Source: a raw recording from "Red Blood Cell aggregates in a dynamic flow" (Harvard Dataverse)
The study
The authors developed an automatic method to detect red blood cell aggregates in microfluidic flow. Human red cells in their own plasma are sheared by a second fluid stream in a microchannel. The collection covers two samples, three hematocrits (5, 10, 15%) and five flow rates, one recording each; sample and temperature are confounded.

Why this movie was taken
It is the condition sample #11, 37 °C, 10% hematocrit, 10 µL/hr, listed shear rate 15.7/s. Transmitted light, 20X, about 0.54 µm per pixel (inferred). It has 60 frames, 0.125 s apart, 0 to 7.4 s, subsampled from 160 frames/s; time since flow onset is unknown, and no stimulus is recorded. The view is cropped to the blood layer, with entraining fluid above, wall below and flow right to left (all inferred). Only the processed version exists: tint is not a stain or an identity but detected object size in each frame, from indigo/blue (smallest) through cyan, green, yellow and orange to red (largest) (order inferred, limits unknown). Black circles appear to mark centroids. Touching or overlapping cells can be tinted as one object, so a colour change need not mean binding or break-up. Motionless specks are probably dirt.

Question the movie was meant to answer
What sizes of red cell aggregate are detected in the flowing layer under this condition?

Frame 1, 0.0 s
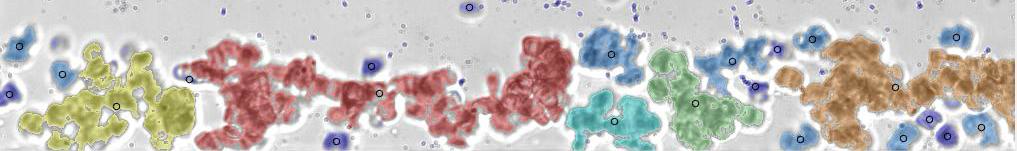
Human red cells are flowing in their own plasma, dragged along a microchannel by a faster neighbouring stream. Red cells are flexible discs about 8 µm across. In plasma, fibrinogen and other large proteins draw their membranes together, by bridging or depletion, into rouleaux and branched clumps. The bonds are weak and reversible: in other work, low shear brings cells together and lets them stay attached, while higher shear peels them apart. Here the listed shear is 15.7/s, which probably allows both processes, and the experiment asks what aggregate sizes persist at 10% hematocrit.

At this moment the blood is strongly clustered. Most of the cell area lies in a few irregular, branched networks with plasma-filled gaps, the largest detected object running roughly 200 µm along the flow. Between them travel small objects, probably single cells to groups of a few, so large and small populations coexist. Some networks narrow to thin necks, as where a small lobe joins its cluster in the close-up; these could be weak adhesions or merely cells touching or overlapping in projection. The entraining fluid above is nearly free of red cells. One frame cannot show whether clusters are growing, breaking or simply passing through.

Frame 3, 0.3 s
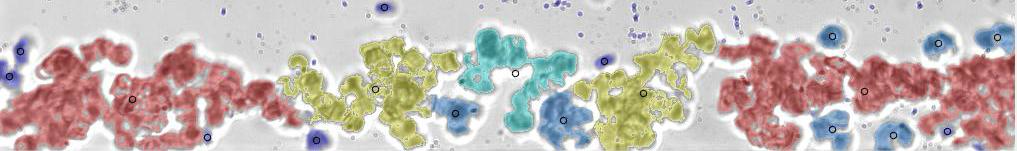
The flow is shearing the clustered layer, so cells far from the wall overtake those near it. A single object at the layer's outer edge travels about 65 µm toward the exit, while one beside the wall moves only about 11 µm. On the inferred scale, that is a gradient of very roughly 4/s, below the listed value, though cell depth is unknown.

This sliding rearranges neighbours. The roughly 200 µm network is no longer detected as one object: its front and middle are now grouped with the cluster ahead. Its dense rear was grouped at 0.1 s with an arch of cells behind, but by 0.3 s that arch is counted apart and the network's rear forms an object of its own, about 85 µm long. The network was therefore probably several compact subclusters joined by weak or merely overlapping necks. Farther back, outer small groups catch up with a slower cluster and become its trailing arm.

Whether these contacts are adhesions cannot be told. Dense cores stay recognisable, suggesting tighter bonding inside than between clusters. The incoming cluster's apparent growth is partly its arrival in view.

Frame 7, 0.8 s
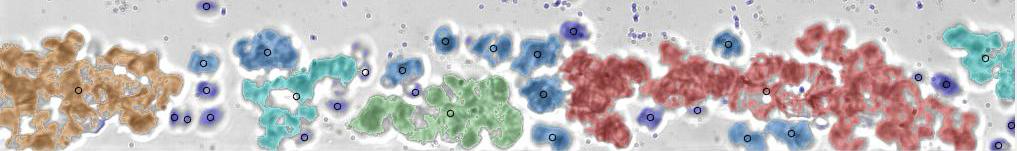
The layer is joining clusters and shedding pieces within the same half second. A fast trailing cluster catches the slower one ahead, and by 0.5 s they are detected as one object over 300 µm long. By 0.8 s the front core has separated again, and the strand along the network's outer side has become a row of small groups. That strand was outrunning the core, so shear probably pulled apart its narrow contacts while the dense, many-contact core held.

Not every join was a bond. A small outer group moved about 140 µm while the cluster core beneath moved about 110 µm; it was counted with the cluster as it passed, then emerged separately. The cluster also slid past wall-side cells that moved only about 20 µm, probably at another depth.

This refines my earlier gradient: the outermost single cell lags these outer groups, so depth as well as distance from the wall probably sets speed.

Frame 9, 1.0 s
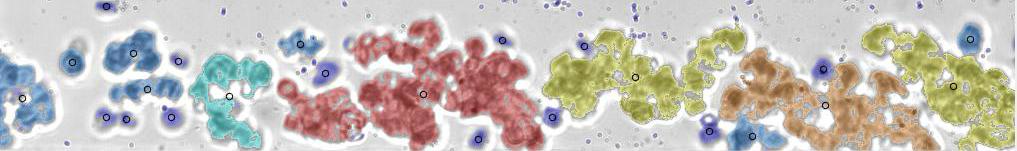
The clusters are exchanging partners: the roughly 220 µm network comes apart while its front core closes on the slower cluster ahead. By 0.9 s that core is grouped with it, and by 1.0 s they form the largest object, about 140 µm long. The rest divides again, and an outer small group that was riding alongside becomes the trailing arm of its front part. Total clustering has not obviously fallen; cores are mainly being regrouped.

Farther ahead, shear seems to have divided a smaller branched cluster. The front of its outer arm outran the wall-side lobe and is now probably grouped with a single cell it caught up with. A thin, few-cell contact would be expected to yield first, though an overlap sliding open would look the same.

Depth matters: two small objects equally far from the wall moved about 21 and 52 µm. Many meetings may therefore be cells passing at different depths, without adhesion.

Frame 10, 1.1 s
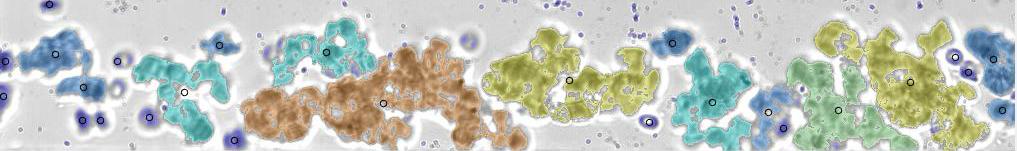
Layers of the largest cluster are sliding past each other. Its outer arm runs about 45 µm toward the exit while the front wall-side lobe moves only about 20 µm, and by 1.1 s the arm is detected separately, ahead along the cluster's outer side. The rest still forms the largest object, about 150 µm long, so losing the arm has not dispersed it. Its length is probably kept up by slow wall-side cells now counted as its tail. The arm still lies close against the core, so one frame cannot tell true peeling from a brief gap between layers.

Two other networks also divide. The one farther back is now counted as several pieces, parting across its thin middle while its denser ends persist. The trailing arm picked up by 1.0 s apparently sheds its tip, suggesting a weak contact or mere overlap.

Detected separations dominate this interval, unlike the earlier exchanges, but one step cannot establish net disaggregation: sliding at different depths would give the same divisions.

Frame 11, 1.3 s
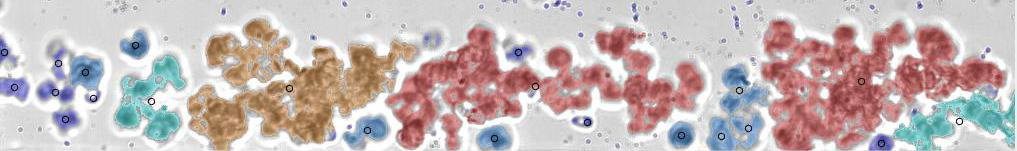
Joining now dominates, reversing the last interval. Toward the rear, two neighbouring clusters, with cells arriving behind them, become one object about 130 µm long. In the middle of the view, a trailing cluster, the next one back and a small outer group are detected as one about 170 µm long. These share the largest size class, but their lobed subclusters and narrow links suggest side-by-side grouping rather than compaction, so new bonds are not shown.

The outer arm is again counted with its cluster, although it still moved about 38 µm against roughly 27 µm for the wall-side lobe. Its separation at 1.1 s therefore did not last, but the two layers are still sliding past each other. Meanwhile the cluster leaves slow wall-side cells behind: one small group stands alone, and others are probably now grouped with the cluster following. At this shear, dense subclusters persist while their contacts, adhesive or only projected, change within 0.125 s.

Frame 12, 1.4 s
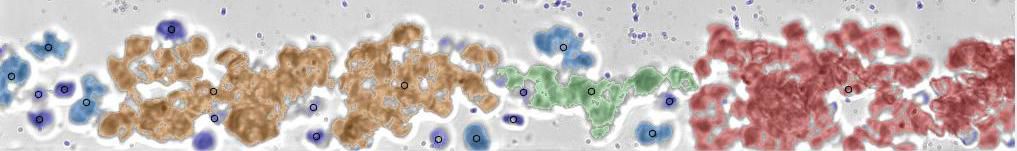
Shear is reversing one of the joins from the last interval while a larger network gathers behind it. The roughly 165 µm object in the middle separates into a compact front cluster about 90 µm long, a thin trailing strand about 105 µm long and a small outer group. That it lasted only about 0.125 s supports my reading of side-by-side grouping. The strand's tail has probably picked up cells from the small group behind, so its length is not evidence of strong bonding.

In the leading cluster, the outer arm advances roughly 45 µm and the dense core about 30 µm. The arm keeps sliding forward yet remains counted with the core, and the cluster probably overtakes part of the small group ahead.

The rear cluster is now counted with its wall-side neighbour and newly arriving dense cells, making an object at least 170 µm long, cut by the view's edge. Much of that growth is arrival and contact or overlap in projection, so new adhesion is not shown.

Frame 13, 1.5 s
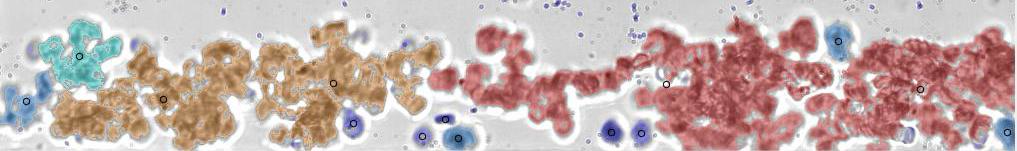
The leading cluster's outer arm slides clear of its core. The arm moves roughly 40 to 45 µm while the dense core behind and below it moves about 27 µm, and the arm is now detected separately, probably together with a single outer cell that was travelling beside it. After several intervals of sliding forward, slow, progressive separation under shear of a loosely held or overlying layer looks more likely than the brief gap seen at 1.1 s.

Meanwhile the middle strand changes partners. It, the small outer group above it and the front of the rear cluster form one object about 220 µm long, joined through narrow links. The back of that rear cluster is counted separately from the dense arriving cells, with plasma between much of their facing edges, although a similar plasma pocket was already present there. The former join therefore probably rested on a few contacts or overlap. Regrouping, rather than net growth, best explains the change.

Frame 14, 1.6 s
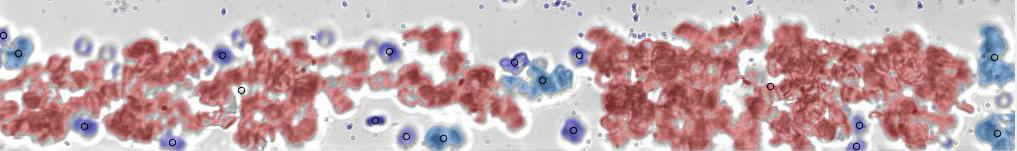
The thin bridge between the middle strand and the rear cluster slides clear of both, while the clusters on either side are regrouped into two long networks. The bridge now appears as two small groups in the plasma gap. These probably moved about 40 µm, against about 35 µm for the rear cluster's front and 25 µm for the strand's wall-side tail. The bridge therefore probably slid ahead of both neighbours rather than being stretched between separating clusters, which fits few-cell contacts or overlap. The rear cluster still advances faster than the strand, so this gap may close again.

Ahead of the gap, the strand is counted with the two clusters in front, making an object about 280 µm long, cut by the view's edge. Behind it, the rear cluster and the dense arriving cells are again one object, about 210 µm long, with a plasma pocket still between them. That division lasted only one interval.

Near the wall, one elongated cell or small group apparently moved about 37 µm past neighbours that moved only 8 µm, more evidence that depth sets speed.

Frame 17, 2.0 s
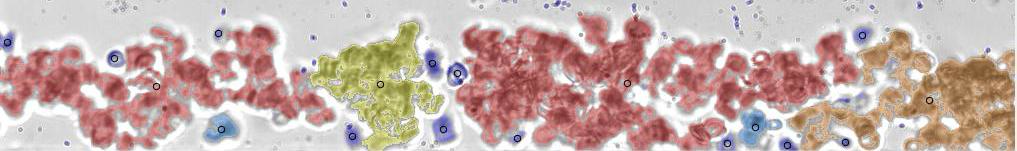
The clusters again swap partners as the faster rear cluster runs into slower cells ahead. Its front moves roughly 45 µm by 1.8 s, against about 30 µm for the strand and bridge groups, and all three become one object over 300 µm long, closing the gap at the bridge. By 1.9 s the strand is again counted with the clusters ahead, so that join was equally short.

Shear then divides the rear cluster. Its front lobe is detected alone at 1.9 s and by 2.0 s is set apart by plasma and a few small groups. Its larger size class does not show aggregation: it has probably taken in the strand's tail end and a small wall-side group it is overtaking, which had moved only about 10 µm per interval. Farther back, the rear portion that separated by 1.9 s appears split by layer, its outer cells rejoining the main cluster while slower wall-side cells group with dense arrivals. Overlap or weak contact explains both.

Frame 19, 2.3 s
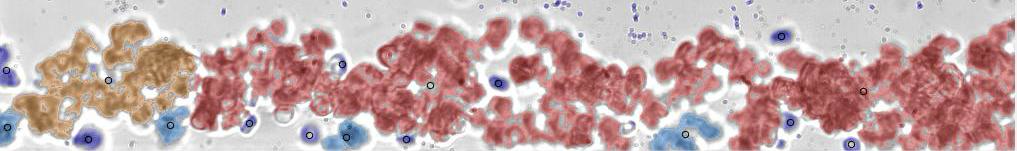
Shear peels the dense incoming cluster by layer. By 2.1 s its outer arm has run roughly 50 µm and separates, while the core moves about 43 µm and the wall-side arm, still counted with it, only about 20 µm. By 2.3 s the outer arm appears grouped with the core again. The core stays compact as it enters, suggesting many contacts; its darkness could also be stacked or overlapping cells.

Ahead, the front lobe set apart at 2.0 s changes partners twice. By 2.1 s it is counted with the network in front of it, not with the main cluster it came from. By 2.3 s it is divided: its dense front stays with that network, while its rear is counted with the main cluster again. The main cluster's branched rear also separates by 2.1 s and is largely regrouped by 2.3 s. The main cluster then spans about 260 µm, and the dense incoming cluster about 190 µm, cut by the view's edge.

Wall-side groups counted with these clusters now stand alone after advancing only about 10 µm in the last step. This supports my 2.0 s suggestion that the lobe's size partly reflected cells it was passing, rather than bonded ones.

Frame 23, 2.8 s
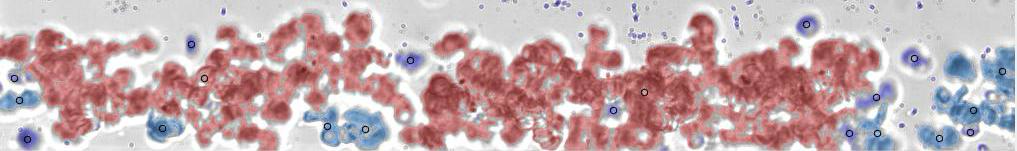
The dense incoming cluster holds together as it crosses the view, while the looser network ahead repeatedly divides and rejoins. That network is detected as several pieces at 2.4 s, largely joined at 2.5 s, divided again by 2.6 s and rejoined by 2.8 s as an object about 215 µm long, cut by the view's edge. Such rapid reversals fit narrow contacts or overlap between subclusters, with little net change.

The dense cluster sheds a front lobe by 2.4 s, but the rest stays one object. Its rear has now entered, showing a length of about 255 µm, with only small groups following in the plasma. Many cell contacts probably keep it coherent, although stacking in depth could look similar.

An outer arm of the cluster advances about 41 µm per interval, against 24 µm for a single cell outside it and 9 µm for a wall-side group. The cluster leaves that group behind, whereas the outer cell is probably now counted with it: an overtaking, not evidence of capture.

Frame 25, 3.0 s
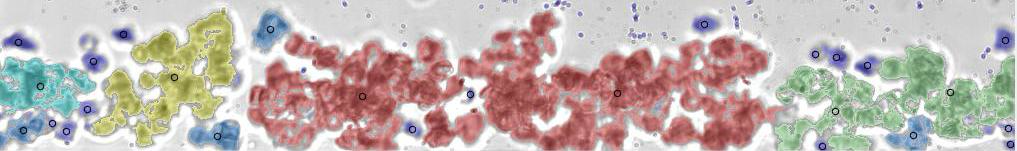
Shear splits the dense cluster across its middle, and the split holds through this interval. By 2.9 s it is counted as two objects of about 140 and 180 µm, and at 3.0 s there are still two, about 120 and 170 µm, lying almost end to end with a narrow plasma-filled seam and a few cells between them. My 2.8 s view of a single coherent cluster was therefore too strong: probably two dense subclusters met at a weak or overlapping junction. The front subcluster's outer lobe stands alone briefly, then rejoins.

Overtaking also changes their make-up. The rear subcluster's outer arm advances about 41 µm per interval, while a wall-side group just ahead of it moves only about 20 µm and is then probably counted with one of the two subclusters.

The looser network ahead divides and swaps partners, its rear regrouping at about 75 µm. An outer lobe previously counted with it moves only about 23 µm per interval and is left behind, so that contact was at most weak. Another loosely branched, plasma-filled cluster now arrives behind.

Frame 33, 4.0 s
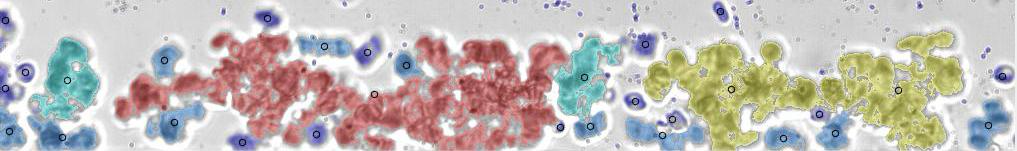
Shear pulls the dense cluster apart while the branched cells arriving behind it form the most connected layer so far. By 3.1 s the dense cluster is counted as three pieces, and by 3.4 s its front and middle are one object again.

By 3.5 s almost the whole layer falls into two objects, the rear one over 300 µm long and cut by the view's edge. Many narrow necks and large plasma pockets suggest crowded subclusters in weak contact or overlap. The network is largely intact at 3.6 s, but by 3.9 s it is several pieces, the longest about 180 µm; by 4.0 s some regroup to about 235 µm.

One division looks more than flicker: from 3.5 to 3.6 s the leading object's rear advances about 36 µm and the follower's front only about 21 µm, opening a plasma gap. The front then leaves the view, so the large object at 4.0 s is mostly other cells, not the dense cluster persisting.

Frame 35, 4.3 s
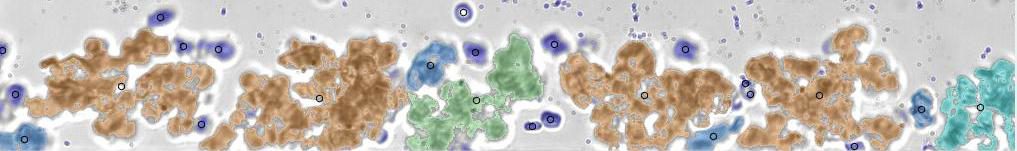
The layer is counted at this instant as four clusters of similar length, roughly 90 to 115 µm, with a smaller group of about 70 µm between the middle two. By 4.1 s the roughly 235 µm network is counted as two objects, and at 4.3 s plasma lies along much of their boundary. It was probably two subclusters meeting at a narrow contact or overlap. The denser rear one was not lagging (its outer lobes moved about 34 µm per interval, the leading tip about 23 µm), so simple stretching is an unlikely cause.

The dense cluster is also thinning at its back. An outer lobe is detected separately while moving almost as fast, whereas the slower group behind it advances only about 19 µm and is now probably counted with wall-side cells the cluster left behind. The following network moves about 23 µm, so the gap ahead of it widens. Its two halves join at 4.1 s and part again by 4.3 s, a brief regrouping rather than growth.

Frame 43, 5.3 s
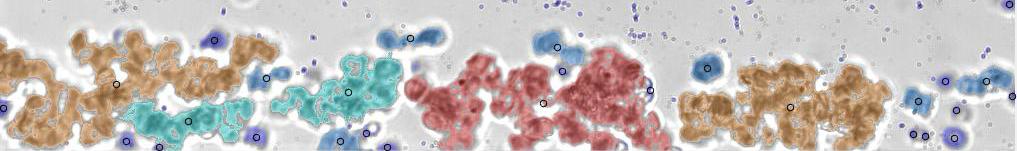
Shear keeps regrouping a layer of subclusters, so the four similar clusters at 4.3 s were only a brief state. By 4.4 s the middle of the layer is one object about 260 µm long. It has divided by 4.6 s, and another join, about 220 µm at 4.9 s, is split again by 5.1 s. This quick turnover still favours weak contacts or overlap over lasting growth.

One dense subcluster stays recognisable from 4.6 to 5.3 s, moving about 30 µm per interval, while its partners change. At 5.1 s it is grouped with the network behind through a narrow wall-side neck. By 5.3 s plasma separates them, and it is counted instead with cells ahead, about 140 µm in all. The neck probably advanced only about 20 µm, so it may have lagged and pulled free.

Farther ahead, a cluster divides by layer: its outer part joins cells in front, leaving a wall-side strand about 70 µm long.

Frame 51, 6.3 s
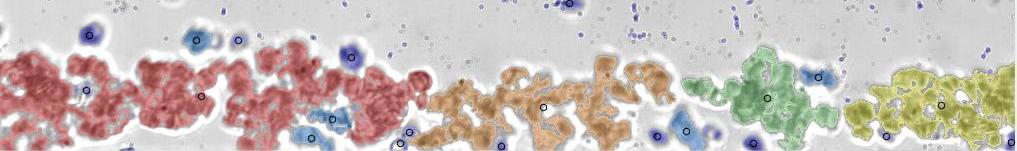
The dense subcluster I followed to 5.3 s survives another second of shear, still moving about 29 µm per interval on average, while its partners keep changing. The cells ahead of it are counted separately at 5.4 s, together again at 5.6 s (about 165 µm) and by 5.8 s with a group farther ahead. Many contacts probably hold the core, whereas its links to neighbours are weak or merely overlapping.

Uneven speed then gathers the layer into long networks. From 5.8 to 5.9 s the following cluster's outer front advances about 32 µm against roughly 21 µm for the cells just ahead, bringing the two close together. At 5.9 s they are still counted as two objects; by 6.0 s they are one, about 245 µm long. By 6.3 s the core, clusters ahead and the follower's front form an object at least 230 µm long, cut by the view's edge. The follower's rear is now counted separately, so this is again partner exchange, not proven growth.

Farther back, an elongated wall-side cell or small group, probably counted with a cluster at 5.9 s, is left alone by 6.1 s, moving only about 6 to 8 µm per interval.

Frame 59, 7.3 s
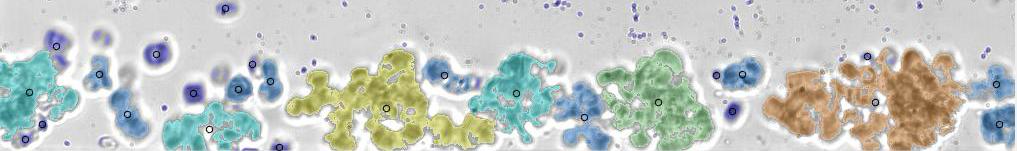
The flow slows markedly as the long network breaks at its rear. Clusters that were advancing about 25 µm per interval near 6 s move about 19 µm by 6.5 s and about 15 µm by 7.3 s, and wall-side cells slow from about 9 to 7 µm. The velocity gradient has therefore nearly halved. The layer also carries fewer cells, which cover about three tenths of the view against nearly half around 2 to 3.5 s.

By 6.4 s the 6.3 s object is counted as three pieces. The junction between the dense cluster and the loose follower then crumbles: it is a row of small groups by 6.8 s and still mostly small groups and single cells at 7.3 s, about 110 µm of layer without a large cluster. Weak few-cell contacts probably gave way, though cells sliding apart in depth would contribute. Unlike most earlier gaps this one persists, perhaps partly because slower sliding brings fewer neighbours past each other.

Farther back, the follower is grouped with two clusters behind it at 6.8 s (about 250 µm), but all three are separate by 7.1 s. At the rear, two pieces join, making about 110 µm, similar to the follower. The layer is thus less connected at 7.3 s, in line with its lower cell content, so weaker adhesion need not be invoked.

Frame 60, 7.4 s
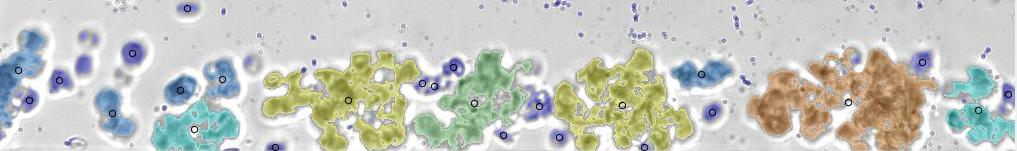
Shear, though now weak, is exchanging a slow wall-side tail between neighbouring clusters while one longer cluster closes up. The loose follower loses its tail and shortens from about 110 to 85 µm. Its front advances about 13 µm but the tail only about 8 µm, and the cluster behind, whose upper part moves about 15 µm, is now counted with it. The next cluster back probably gains part of a slower group it is overtaking. Neither gain shows bonding.

In the rear cluster, the dense back half advances about 16 µm and the front about 8 µm, shortening it by roughly 6 to 8 µm. This probably presses cells together or increases overlap. The dense cluster ahead is leaving, so its smaller size class is not proof of break-up.

The slow flow of the last second continues: clusters move about 15 µm per interval, roughly half the speed of most of the recording. The outermost cell moves only about 20 µm, suggesting a gradient near 1.5/s. Bonds would be pulled less hard at this speed, yet no cluster has visibly grown except by cells changing neighbours.

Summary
Red cells in plasma attach weakly and reversibly, probably through fibrinogen and other large proteins; shear both brings clusters together and separates them. Outer cells and clusters generally overtake wall-side ones, and unequal speeds at similar wall distances suggest that cell depth also matters. From 0 to 2.8 s, networks roughly 200 to over 300 µm long repeatedly joined and divided, often within 0.125 to 0.25 s, while denser cores stayed recognisable. The dense incoming cluster parted into two by 2.9 s and was still two at 3.0 s, so it probably contained subclusters. Detected connection peaked near 3.5 s, when cells covered nearly half the view, fell briefly to several clusters of about 70 to 115 µm at 4.3 s, then recovered: one dense subcluster persisted from 4.6 to at least 6.3 s while changing neighbours. Clusters moved about 28 µm per interval at first, about 33 to 38 µm from 0.9 to 2.5 s and 25 to 28 µm until about 6 s, then slowed to about 15 µm by 7.4 s, when most large clusters were about 40 to 100 µm long and cells covered less than a third of the view. Many contacts probably hold cores; links between them are weak or only overlaps in projection.

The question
Partly answered. Detected objects range from probable single cells, about 8 to 13 µm, through few-cell groups, to clusters of roughly 55 to 115 µm and networks of 150 to over 300 µm, some cut by the view's edge. The largest cover very roughly 10,000 µm². Small and large objects coexist throughout. The longest objects probably overstate bonded aggregates: most links changed within a few frames, and in the same kind of 60 µm deep channel the authors report that aggregates in different planes overlap and that time-averaged sizes at 10% hematocrit above 10/s were about 200 to 1500 µm² (PMC6053157). The visible gradient here is about 3/s early and 1.3/s late, below the listed 15.7/s, perhaps because cells at many depths are seen together. All lengths use an inferred scale; the 487 µm field given in that paper would shorten them by about a tenth if it spans this view. One recording cannot show how flow rate, hematocrit or temperature sets these sizes. In sampled frames from the same sample and hematocrit, 35 µL/hr showed mostly separate clusters and visible rouleaux, and 7.5 µL/hr showed networks spanning most of the view, as shear-driven dispersal would predict.

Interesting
First, dense cores outlast the links between them. This could mean two levels of cohesion, many-contact cores and few-contact bridges. I am moderately sure of the persistence, less of the bonding. Depth-resolved imaging, and comparison with washed cells in non-aggregating buffer at matched hematocrit and flow, would separate adhesion from crowding.

Second, the layer slowed by about half after 6 s without gathering into larger clusters, although slower shear should favour aggregation. Fewer cells were in view by then, so there were fewer partners to meet; bonds may also need longer to form. The 7.5 µL/hr recording speeds and slows similarly, so fluctuating delivery is a likely cause. I am sure of the slowing and the lower cell cover, unsure of their cause. Velocimetry with cluster tracking and cell counts over longer recordings would test it.

Third, some wall-side cells moved only about 6 to 20 µm per interval while neighbours passed. Slow flow near a channel surface is likeliest; drag or weak adhesion there is possible, with low confidence. Comparing cell speed with tracer beads at the same depth, on coated and uncoated channels, would test this.

